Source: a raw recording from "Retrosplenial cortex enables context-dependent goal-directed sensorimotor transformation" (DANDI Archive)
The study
Thirsty head-fixed mice learn to lick for water within 1 s of a 3 ms single-whisker deflection, but only during one of two background noises, which alternate every 20 trials. Licking after a 10 ms tone is always rewarded. The authors ask how context changes cortical activity flow from sensation to movement.

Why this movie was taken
It is one of many widefield recordings from calcium-indicator mice and calcium-insensitive controls, and was not chosen for what it shows. Awake mouse PB174 (female; line inferred) carries jRGECO1a: brighter means more neuronal population calcium, but blood volume and movement also alter brightness. One dF/F panel shows left dorsal cortex through the skull, anterior right, lateral up, midline along the bottom; the top right corner is outside the brain. Pink noise plays (whisker not rewarded). Whisker deflections at 2.9 and 12.6 s, no-stimulus trial at 21.9 s; no lick response recorded. Approximate atlas positions (x from left, y from top, %): whisker S1 (36,42), S2 (34,26), whisker M1/M2 (70,81), retrosplenial (43,90). Frames average 15 raw frames (0.15 s); 27.8 µm pixels; each pixel's 25th percentile subtracted; no haemodynamic, motion or bleaching correction. Single cells are not resolved.

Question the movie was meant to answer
Does cortical brightness change around these trials or at other times, and where?

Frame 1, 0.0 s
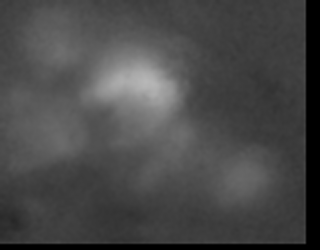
The left dorsal cortex of an awake mouse is already active, almost three seconds before any whisker deflection. Its neurons carry jRGECO1a, which brightens as calcium enters during firing, so each patch reports a pooled population, with some contribution from blood volume and movement.

From other work, a deflected whisker signals through brainstem and thalamus to whisker S1, then S2 and whisker M1/M2, and in trained mice on to frontal areas that help turn sensation into licking (PMC8285666). Here pink noise marks the context in which the whisker is unrewarded, so the experiment asks how far that sensory volley travels when the mouse should withhold licking.

At this moment, somatosensory cortex is the most active territory: a crescent passes between the whisker S1 and S2 positions but peaks anterior to both, probably in a face representation, at about 7% against 3 to 4% at either whisker position. A weaker focus sits in frontal cortex, slightly anterior and lateral to the whisker M1/M2 position. Modest signal also covers posterior cortex, probably visual, and a posterolateral patch that may be auditory, while retrosplenial and much of anterolateral cortex stay low. Paired sensory and frontal activity would fit self-generated whisking or facial movement, or spontaneous activity in connected areas; one frame cannot separate these.

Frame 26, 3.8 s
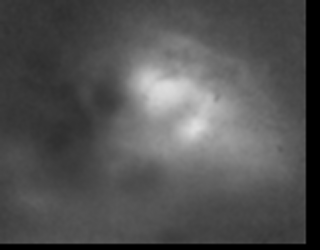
The cortex adds a whisker-area response to a face burst already under way, then shifts to a stronger anterior state. Before the deflection, activity is restless: an anterolateral frontal and anterior somatosensory territory lights up at 1.2 s, then visual and medial parietal-somatosensory cortex, probably trunk or limb areas, by 2.5 s. From 2.7 s a focus anterior to whisker S1, probably face cortex, is also firing. At 3.0 s, just after the deflection, whisker S1 and S2 jump from about 3% to 6-7%, widening that focus into a crescent, and a frontal focus near whisker M1/M2 rises; by 3.1 s the crescent has lost almost half its signal. Place and timing fit a sensory volley, in which S1 and S2 respond first (PMC8285666), but the peak stays in the face area that led, and nearly the same pattern appeared unprompted at 0.0 s.

The face-frontal pair returns at 3.5 s. By 3.8 s the brightest foci flank the tongue-jaw S1 position, probably in face and forelimb cortex, and activity spreads into frontolateral cortex, including tongue-jaw M1, while whisker S1 and posterior cortex fall low. At 0.9 s, this is late for direct whisker input. Self-generated orofacial or limb movement is my best guess, though no lick response was recorded; blood volume or brain motion may contribute.

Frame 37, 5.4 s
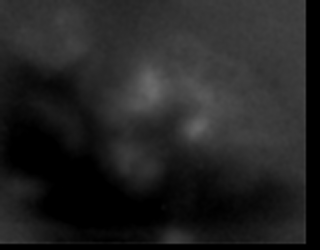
The cortex alternates between anterior and posterior states with no new stimulus. After 3.8 s the anterior activity collapses within about half a second, and weaker signal appears in medial and posterior cortex. By 4.8 s the strongest patch is posterior to whisker S1, probably in visual cortex, with an arm reaching toward S2, and at 5.0 s medial, probably limb, cortex fires. At 5.1 s the anterior pattern returns, with foci again beside the tongue-jaw S1 position and the same frontolateral spread. This unprompted repeat, 2.2 s after the deflection, weakens a whisker-evoked explanation for the 3.8 s state and favours a recurring network state, perhaps tied to bouts of orofacial or limb movement.

Those foci are still strong at 5.2 s. One 0.15 s step later, at 5.4 s, they have dimmed to faint remnants, while visual, retrosplenial and medial frontal cortex have dropped steeply, and a faint medial somatosensory patch persists. Such a fast, broad drop probably reflects a synchronous pause in firing; blood volume is too slow to explain it alone, but brain motion could contribute, since jRGECO1a itself needs about 0.4 s to lose half its signal after visual stimulation (PMC4846379).

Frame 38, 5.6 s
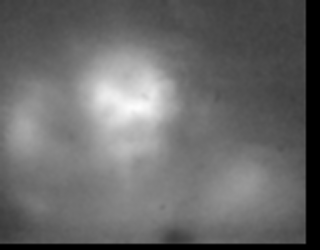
The whisker somatosensory cortex fires strongly as a population 2.7 s after the deflection, with no new stimulus. Within about 0.2 s of the broad trough, activity rises across nearly all of the dorsal cortex and is strongest in whisker S1, spreading laterally toward S2, anteriorly into probable face cortex and more weakly toward the midline. A second focus appears in frontal cortex, just anterior and lateral to the whisker M1/M2 position, and a third in posterior, probably visual, cortex.

This resembles the sensory-frontal pairing at 0.0 and 3.0 s, and whisker S1 now reaches a higher level than it did after the deflection, so the 3.0 s pattern is even less secure as a whisker-evoked volley. Whisker S1 and M1 are reciprocally connected, so self-generated whisking or a spontaneous rebound from the preceding pause could recruit both. The jump is too fast for blood volume alone. A small midline spot brightens with its surroundings but far less, so it probably holds little indicator; brain motion may still add to the broad rise.

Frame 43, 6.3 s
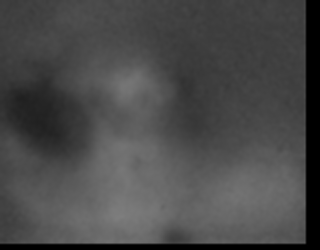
The somatosensory burst breaks into a sequence of regional activations and then ends in a pause. At 5.7 s activity leaves its whisker S1 peak and spreads medially, probably into limb and trunk cortex, while the posterior focus weakens. At 5.8 s the burst fades as frontolateral cortex drops into a deep trough. By 6.0 s firing concentrates anterior and slightly lateral to whisker S1, probably in a face representation, paired with the familiar frontal focus near whisker M1/M2. Retrosplenial signal strengthens through 6.2 s. At 6.3 s the face focus collapses and probable visual cortex falls lowest, leaving weak medial activity.

The deep drops occur in different regions at different times, so pauses can be local as well as broad. Blood volume is probably too slow to explain these steps. Self-generated facial movement could recruit the face-frontal pair, but without behavioural video, spontaneous network activity fits equally well.

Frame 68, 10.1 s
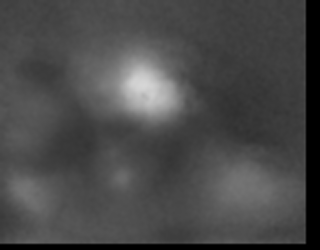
A compact patch of somatosensory cortex fires strongly 7.2 s after the last deflection and 2.5 s before the next, the latest of several bursts after the broadest trough so far. At 6.9 s retrosplenial cortex is active, with small somatosensory foci. By 7.5 s posterior cortex leads while a trough crosses anterior sensorimotor cortex, which reverses by 8.1 s. Activity gathers around whisker S1 and a probable face area at 8.9 s, visual cortex switches off at 9.0 s and on again at 9.2 s, then at 9.4 s nearly all of dorsal cortex falls, deepest medially and frontally, while a patch around whisker S1 is partly spared.

The recovery is immediate: by 9.6 s the probable face area is already firing at about 7%, with the frontal focus near whisker M1/M2 following at 9.8 s. A second, partial trough at 9.9 s precedes the 10.1 s burst, again anterior to whisker S1 and paired with the frontal focus. Repeated bursts after brief troughs fit rebound from synchronous pauses, or facial movement engaging linked areas. The 9.4 s fall lasts only one 0.15 s sample and spares the area outside the brain, which argues against an illumination change, but brain motion could exaggerate it.

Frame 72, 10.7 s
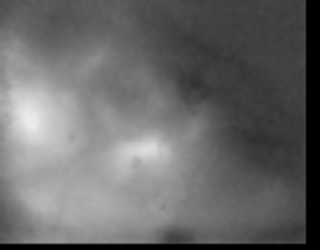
The cortex hands its activity from the face-frontal pair to posterior and medial areas, still 1.9 s before the next deflection. At 10.2 s the face burst weakens and spreads anteriorly while posterior and medial cortex fall into a trough. By 10.4 s the face and frontal foci are distinct again, their joint waxing and waning supporting a functional link, and probable visual cortex begins a rise that continues through 10.7 s.

The medial somatosensory cortex, probably limb areas, lags: it drops into a local trough at 10.5 s, then fires strongly at 10.7 s along that trough's lateral side, as the face burst ends and frontolateral cortex stays low. A local pause followed by rebound fits this reversal, as does limb movement, or an arousal change behind the wider posterior rise. Thin oblique streaks suggest that vessels or brain motion add to the signal.

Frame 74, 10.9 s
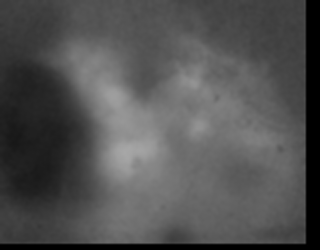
The cortex now silences its posterior areas while activity moves anteriorly, still 1.7 s before the next deflection. Probable visual cortex, a peak at 10.7 s, has mostly faded by 10.8 s as medial somatosensory cortex, probably limb areas, peaks and a lateral patch just posterior to S2, perhaps auditory or S2, becomes active. By 10.9 s posterior cortex is in a deep trough, while a weaker band of activity runs from that lateral patch past whisker S1 to the fading medial focus. Frontolateral cortex rises modestly, with two small foci in probable face and forelimb areas.

The trough has a steep anterior edge, probably near the border between visual and somatosensory areas, which fits a regional pause in firing after a burst better than whole-brain motion. Blood volume should change more slowly, although the fine frontal mottling suggests some vessel or motion signal. A shift in arousal or movement could drive the alternation, but the sequence alone does not show that activity travelled between these areas.

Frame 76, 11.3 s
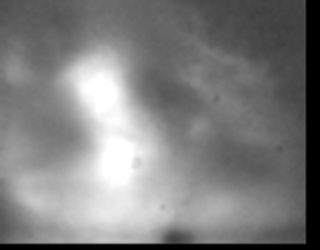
The somatosensory cortex builds its strongest burst so far, 1.3 s before the next deflection. Two populations grow within the existing band. The medial one, probably trunk or limb cortex, leads at 11.1 s; a lateral one near the whisker S1-S2 border catches up by 11.3 s, when both peaks saturate the display. They intensify largely in place, which suggests local recurrent excitation or shared thalamic drive more than a wave crossing the cortex.

Posterior cortex begins to refill within 0.2 s, yet the burst is strongest in tissue that was already active beside the trough, so rebound from a local pause cannot be the whole explanation. Retrosplenial cortex also rises strongly, to about 9%, and the region at whisker M1/M2 reaches about 6%, its highest level so far, while a probable forelimb focus peaks at 11.1 s and fades. Whole-body movement or an arousal shift could recruit this combination, as could spontaneous network activity.

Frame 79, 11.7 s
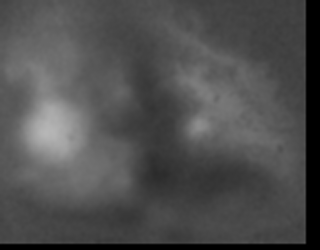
The somatosensory burst shuts down within about 0.3 s, leaving activity in posterior cortex, still 0.9 s before the next deflection. The lateral population near the whisker S1-S2 border fades first, by 11.4 s, while the medial, probable trunk or limb population outlasts it and is weak by 11.6 s. These separate endings suggest two local circuits sharing a trigger, rather than one unit. Firing probably stops abruptly, since the signal can fall no faster than the indicator releases calcium.

As the burst fades, posterior cortex rises broadly at 11.4 s, then contracts to a compact patch, probably visual, which holds its signal while neighbours quieten. Probable face cortex and medial frontal cortex near whisker M1/M2 fall into separate troughs, and by 11.7 s low activity extends through anterior somatosensory cortex. Frontolateral cortex meanwhile recovers around a small, probable forelimb focus. Limb movement or spontaneous network switching could explain this. The midline spot now blends into its dimmed surroundings, so it may be mostly a non-responsive vessel or skull feature.

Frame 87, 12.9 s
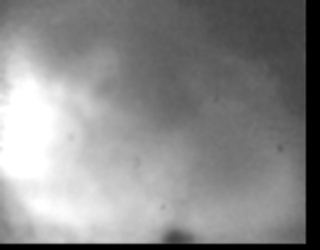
The cortex fires a compact whisker-area response within about 0.2 s of the second deflection, then a much larger posterior burst. Before the stimulus, activity moves from near whisker S1 at 11.8 s to probable limb cortex at 12.2 s, as visual cortex falls into a trough, then to a probable face area by 12.4 s, and whisker S1 is already climbing. At 12.8 s the peak lies on whisker S1, with an arm toward S2, almost exactly where deflections in two other recordings of this mouse are followed by a local peak. The step, about 2.5%, is no larger than many spontaneous ones in this movie, so it is the place and delay, more than the size, that make a whisker-evoked volley more credible than I judged at 5.6 s.

By 12.9 s probable visual cortex saturates the display and retrosplenial cortex rises strongly, as the S1-S2 crescent fades or is masked. The whisker M1/M2 region, low at 12.8 s, climbs to about 5.5%, but within a rise too widespread to mark relayed whisker input. Posterior recovery had begun before the deflection, so this may be rebound from the trough, with arousal or movement amplifying it. The area outside the brain barely brightens, arguing against an illumination change; motion remains possible.

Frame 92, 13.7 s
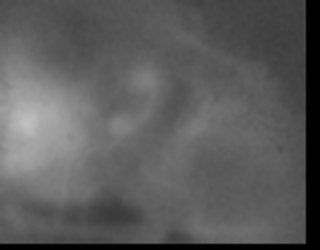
The posterior burst winds down in two phases as neighbouring areas part ways. Retrosplenial cortex dims sharply by 13.1 s, while probable visual cortex loses much of its spread by 13.2 s but keeps a strong core, which then fades slowly in place. Firing has probably dropped, with indicator clearance and perhaps some continued activity making the tail.

From 13.5 s a trough opens in retrosplenial cortex and by 13.7 s it spreads posteriorly along the midline. This fits a local pause after the burst, though a delayed rise in blood volume could also darken this tissue.

Meanwhile two weak foci emerge anterolateral and medial to the whisker S1 position, probably in face and limb or trunk cortex, about 0.9 s after the deflection. They are too late for direct whisker input and far weaker than the anterior state at 3.8 s, so small movements or spontaneous activity fit better. The whisker M1/M2 region, which had joined the widespread rise, decays smoothly from about 4% at 13.1 s to 2% at 13.7 s. It forms no distinct focus, so this trial shows broad frontal involvement but cannot tell relayed whisker input from the general burst.

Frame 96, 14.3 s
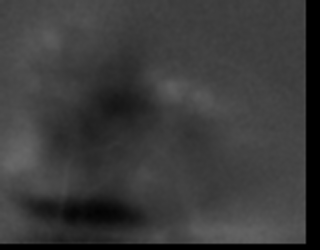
The cortex runs through two brief anterior patterns and then falls into a broad pause, 1.2 to 1.7 s after the deflection. At 13.8 s the probable face area fires strongly, again with a weaker frontal focus near whisker M1/M2. The pair fades by 14.0 s, and activity shifts anteriorly at 14.1 s to one focus in face cortex and another beside the tongue-jaw S1 position, with frontolateral spread over tongue-jaw M1. This resembles the anterior state of 3.8 and 5.1 s, though it is weaker and its second focus is more lateral, so a recurring orofacial movement, or network state, fits better than whisker input.

By 14.3 s those foci are dim and troughs deepen over whisker S1 and retrosplenial cortex, much as the trough followed at 5.4 s. The retrosplenial trough had filled at 13.8 s and returned at 14.1 s, too fast for the delayed blood-volume rise I suggested at 13.7 s to explain alone; interrupted firing is likelier, with motion possible. Visual activity meanwhile breaks into an arc, then shrinks to a weak posterior remnant.

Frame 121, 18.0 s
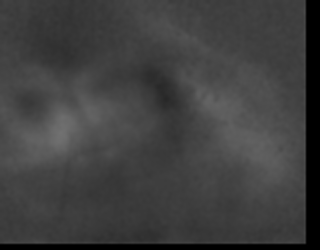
The cortex cycles between orofacial and posterior activity, 2 to 5 s after the last deflection and with no new stimulus. Tongue-jaw S1, a probable forelimb focus and frontolateral cortex fire at 14.6 s, after the 14.3 s pause, and again more weakly at 15.2 s as visual cortex drops into a trough. By 15.5 s face, forelimb and frontolateral cortex are themselves in a deep trough, while medial cortex and a lateral patch near S2 or auditory cortex are active.

The face-frontal pair reappears at 16.2 s. At 17.0 s the face area fires strongly together with frontolateral cortex, while visual cortex falls below the display range. Tongue-jaw and frontolateral cortex fire again at 17.6 s as retrosplenial cortex stays low, then dim by 18.0 s, with visual cortex and, briefly, whisker S1 recovering.

Frontolateral bursts thus come without a face burst (14.6 s), with one (17.0 s) or after one (17.6 s), so no fixed sequence links them. Bouts of orofacial or limb movement, or two networks trading activity, fit better. These reversals are too fast for blood volume alone; fine frontal mottling suggests added motion or vessel signal.

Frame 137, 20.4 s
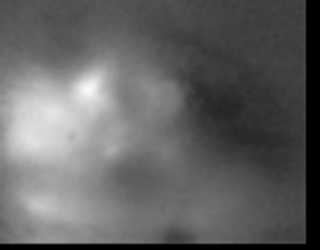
The posterior cortex fires its broadest burst of this interval 7.8 s after the last deflection and 1.5 s before the no-stimulus trial, so no whisker input explains it. A probable face focus leads at 18.5 s beside a deep frontal trough, then fires strongly at 18.6 s with its frontal partner; frontolateral and visual cortex activate together at 18.8 s, and face and whisker S1 burst at 18.9 s. By 19.2 s visual cortex and a focus posterior to whisker S1 dominate, then nearly everything falls by 19.6 s, partly sparing probable limb cortex.

Visual cortex recovers by 20.0 s as frontal cortex sinks deeply. At 20.3 s the balance flips: the face-frontal pair fires strongly while visual cortex drops into a trough. Only 0.15 s later, at 20.4 s, the visual and whisker-border populations fire again in nearly the places active at 19.2 s, joined by medial posterior cortex. This stronger repeat fits rebound from a pause, with arousal or movement possibly amplifying it. Swings this fast exceed what blood volume alone could produce, and the steady area outside the brain argues against an illumination change; motion remains possible.

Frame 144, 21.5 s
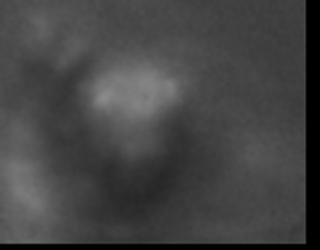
The whisker somatosensory cortex fires two strong bursts and then falls into a pause, all before the no-stimulus trial at 21.9 s. At 20.6 s the population at the posterior whisker S1-S2 border saturates the display, with activity in medial, probably limb or trunk, and face cortex and weakly near whisker M1/M2, as the frontal trough partly fills. This burst fades while visual activity dims, then visual cortex recovers by 21.0 s. At 21.1 s a second saturating burst sits just anterior to whisker S1, paired with a clear whisker M1/M2 focus that outlasts the peak. This fits S1-M1 coupling, probably through self-generated whisking or spontaneous network activity.

By 21.3 s the burst weakens into two foci, and by 21.5 s a deep trough surrounds its remnant, reaching retrosplenial cortex. So rapid a collapse fits interrupted firing better than blood volume alone. Such bursts without a deflection mean that whisker S1 signal cannot by itself identify a whisker-evoked volley; timing across trials is needed.

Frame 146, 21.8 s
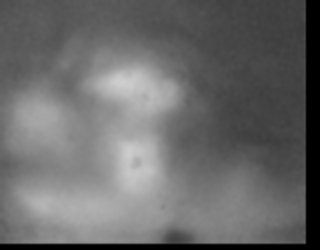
The somatosensory cortex reignites in a third saturating burst, then hands activity to medial and posterior cortex, all just before the no-stimulus trial at 21.9 s. At 21.6 s the probable face area fires just anterior to whisker S1, growing from the remnant spared by the pause, so persistent local excitability or renewed thalamic drive fits better than rebound from the silenced tissue. The frontal focus near whisker M1/M2 joins it again, and tongue-jaw S1 fires too, so the burst covers most of the orofacial map. Bursts at 20.6, 21.1 and 21.6 s, with shifting peaks, hint at a rhythm of about 2 Hz, perhaps from repeated facial movements, though three are too few to establish one.

Posterior cortex falls into a deep trough during the burst, then by 21.8 s fills strongly in probable visual and retrosplenial areas. A medial patch, probably limb or trunk cortex, also fires where the trough lay at 21.5 s, as the face and frontal foci fade. Here rebound from a pause is plausible, and an arousal shift or limb movement could contribute.

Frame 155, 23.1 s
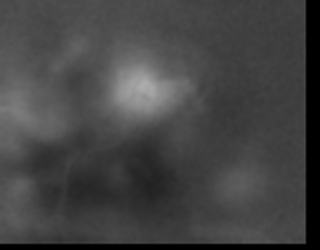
With no whisker deflection at 21.9 s, the cortex keeps cycling through strong regional bursts. Probable visual cortex, already rising at 21.8 s, just saturates at 21.9 s; by 22.2 s it has dimmed and medial, probably limb or trunk, cortex is near its peak beside a frontolateral trough. That burst collapses by 22.5 s and returns weakly at 22.6 s. Limb movement or an arousal shift could drive this succession, as could spontaneous network activity.

No whisker S1-S2 crescent stands out in the first 0.3 s of the trial, where whisker S1 holds at 3 to 4%, which modestly supports a whisker-evoked response at 12.8 s. By 22.8 s, however, the face-frontal pair fires, just anterior to whisker S1 and near whisker M1/M2. A similar pair followed the second deflection at 13.8 s, so activity this late needs no whisker input.

The pair all but vanishes at 22.9 s as frontolateral cortex drops into a deep trough. By 23.1 s the face focus is climbing again, with only a weak frontal partner, while medial and retrosplenial cortex enter a trough of their own, probably a pause in firing. A thin vessel-like line stays brighter there, as expected if it carries little indicator signal.

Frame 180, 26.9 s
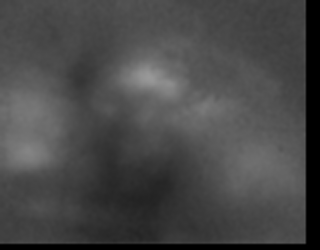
The cortex goes through a run of sensory-frontal episodes 1.3 to 5 s into the no-stimulus trial, again without whisker input. The strongest comes at 23.3 s, when the probable face area saturates the display, the frontal focus near whisker M1/M2 reaches about 6%, and whisker S1, tongue-jaw, limb and retrosplenial cortex join. A smaller pair at 23.6 s collapses by 23.7 s into a trough across somatosensory cortex, sparing a lateral focus posterior to S2, perhaps auditory cortex. At 24.3 s nearly all of dorsal cortex brightens, led by probable visual and face areas; the face-frontal pair fires again at 24.6 and 25.1 s. Facial movement or spontaneous network activity could drive the repeats, though motion or blood volume may add to the broad rise.

Visual cortex has meanwhile reversed into a trough, deepest at 25.2 s. After a brief rise it recovers gradually: activity curves around the trough's medial edge at 25.6 s, forms a fuller arc by 26.3 s and fills the patch by 26.9 s, as if neighbouring visual areas recovered at different times. A probable forelimb focus and tongue-jaw cortex fire at 26.0 s while face cortex is low, and a weaker face-frontal pair returns by 26.9 s.

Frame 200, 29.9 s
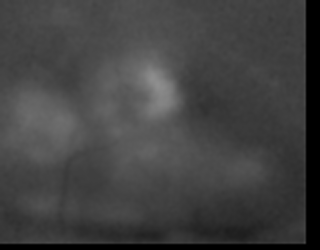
The orofacial cortex falls silent and later fires again while posterior cortex switches on and off, 5 to 8 s into the no-stimulus trial. By 27.3 s the face focus has reversed into a deep trough that runs through the tongue-jaw S1 and M1 positions. The frontal focus near whisker M1/M2 dips too, but less, and recovers within 0.15 s while the orofacial trough persists, so shared silence only weakly supports their coupling. Medial, probably limb or trunk, cortex is largely spared, so this is not a whole-brain pause.

Visual cortex falls at 27.3 s, flickers on at 27.5 s, then stays low as frontolateral cortex fires at 28.2 s. At 28.5 s visual, retrosplenial and medial somatosensory cortex share one deep trough, while a face focus persists. Visual cortex returns by 28.8 s beside a small, probable forelimb focus, drops again at 28.9 s and returns at 29.1 s. Swings of 5 to 6% in 0.15 s are too fast for blood volume and quick even for jRGECO1a, which needs about 0.4 s to lose half its signal after visual stimulation (PMC4846379), so motion may add. After another local trough at 29.4 s, the face area fires at 29.7 to 29.9 s with a weaker frontal focus. Facial movement or spontaneous network activity could drive this; whisker input cannot.

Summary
The dorsal cortex of this awake mouse behaves as linked regional populations that fire in short bursts and fall into local or broad pauses, with or without a stimulus. jRGECO1a reports their pooled calcium, mixed with some blood-volume and motion signal. A somatosensory crescent peaking in a probable face area was paired with a frontal focus near whisker M1/M2 at 0.0 s, before any deflection. Similar sensory-frontal pairs recurred at 3.0, 5.6, 6.0, 10.1, 13.8, 21.6, 22.8, 23.3 and 29.7 s. A second group, around tongue-jaw S1 and frontolateral cortex, fired at 3.8, 5.1, 14.6 and 17.6 s, with no lick response recorded. Whisker S1 rose just after both deflections, at 3.0 and 12.8 s; a much larger posterior burst came at 12.9 s. Strong bursts at 11.3, 20.4, 20.6, 21.1, 21.6 and 23.3 s had no preceding deflection close enough to drive them. Whole regions reversed within 0.15 s, unlike a calcium-insensitive control recording, whose brightness drifted over seconds; blood volume may therefore add slow drift but not these steps. Two other recordings of this mouse, in rewarded noise, changed more smoothly. Large, slow-frequency fluctuations are typical of quiet wakefulness (PMC6331430), so a quiet, disengaged state is as good a candidate as bouts of movement. No behaviour was filmed here.

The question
Partly. Cortical brightness changes around the trials, but also throughout the movie. Whisker S1 rose by about 4% at 3.0 s and 2.5% at 12.8 s, just after the deflections, and did not rise in the first 0.3 s of the no-stimulus trial. The 12.8 s peak lay where deflections in other recordings of this mouse produce a local peak; the 3.0 s response was superimposed on a face burst that had begun at 2.7 s. That modestly supports a sensory response. However, steps of 2.5% or more occurred at 30 of 199 frame intervals, and whisker S1 reached 10 to 11% unprompted at 5.6, 11.3, 20.6 and 21.1 s. The whisker M1/M2 region rose weakly at 3.0 s and to about 5.5% at 12.9 s, within a widespread burst; its highest level, about 6%, came unprompted at 11.3 s. Two deflections in one context cannot show how context changes propagation, and uncorrected blood-volume and motion signals remain.

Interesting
1. The probable face area and the frontal focus near whisker M1/M2 fire together repeatedly. After the mean cortical signal is removed their correlation is 0.66, against 0.19 for whisker S1 and that focus, so the partner of the frontal focus is the face area more than whisker S1. They may form a coupled sensorimotor circuit. I am fairly sure of the co-variation, but not of its cause. Test: film the whiskers and face, regress out movement, then silence one area optogenetically and record the other.

2. Probable visual and retrosplenial cortex fired massively at 12.9 s, 0.3 s after a deflection, but not comparably after the first. This could be rebound from the 12.2 s trough, or arousal triggered by the touch. Confidence is low. Test: sort many trials by pre-stimulus cortical state and pupil size, with haemodynamic correction and calcium-insensitive controls.

3. Some troughs lead straight into strong activity (5.4 to 5.6 s, 20.3 to 20.4 s), but across the movie only the medial, probably limb, cortex burst after its troughs more often than chance; other areas did not. General rebound is therefore not supported, and the 11.3 s burst grew in already active tissue. Some falls are also quick for an indicator that takes about 0.4 s to lose half its signal after visual stimulation (PMC4846379), so motion may deepen them. Confidence is moderate for pauses, low for rebound. Test: combine imaging with laminar electrode recordings.

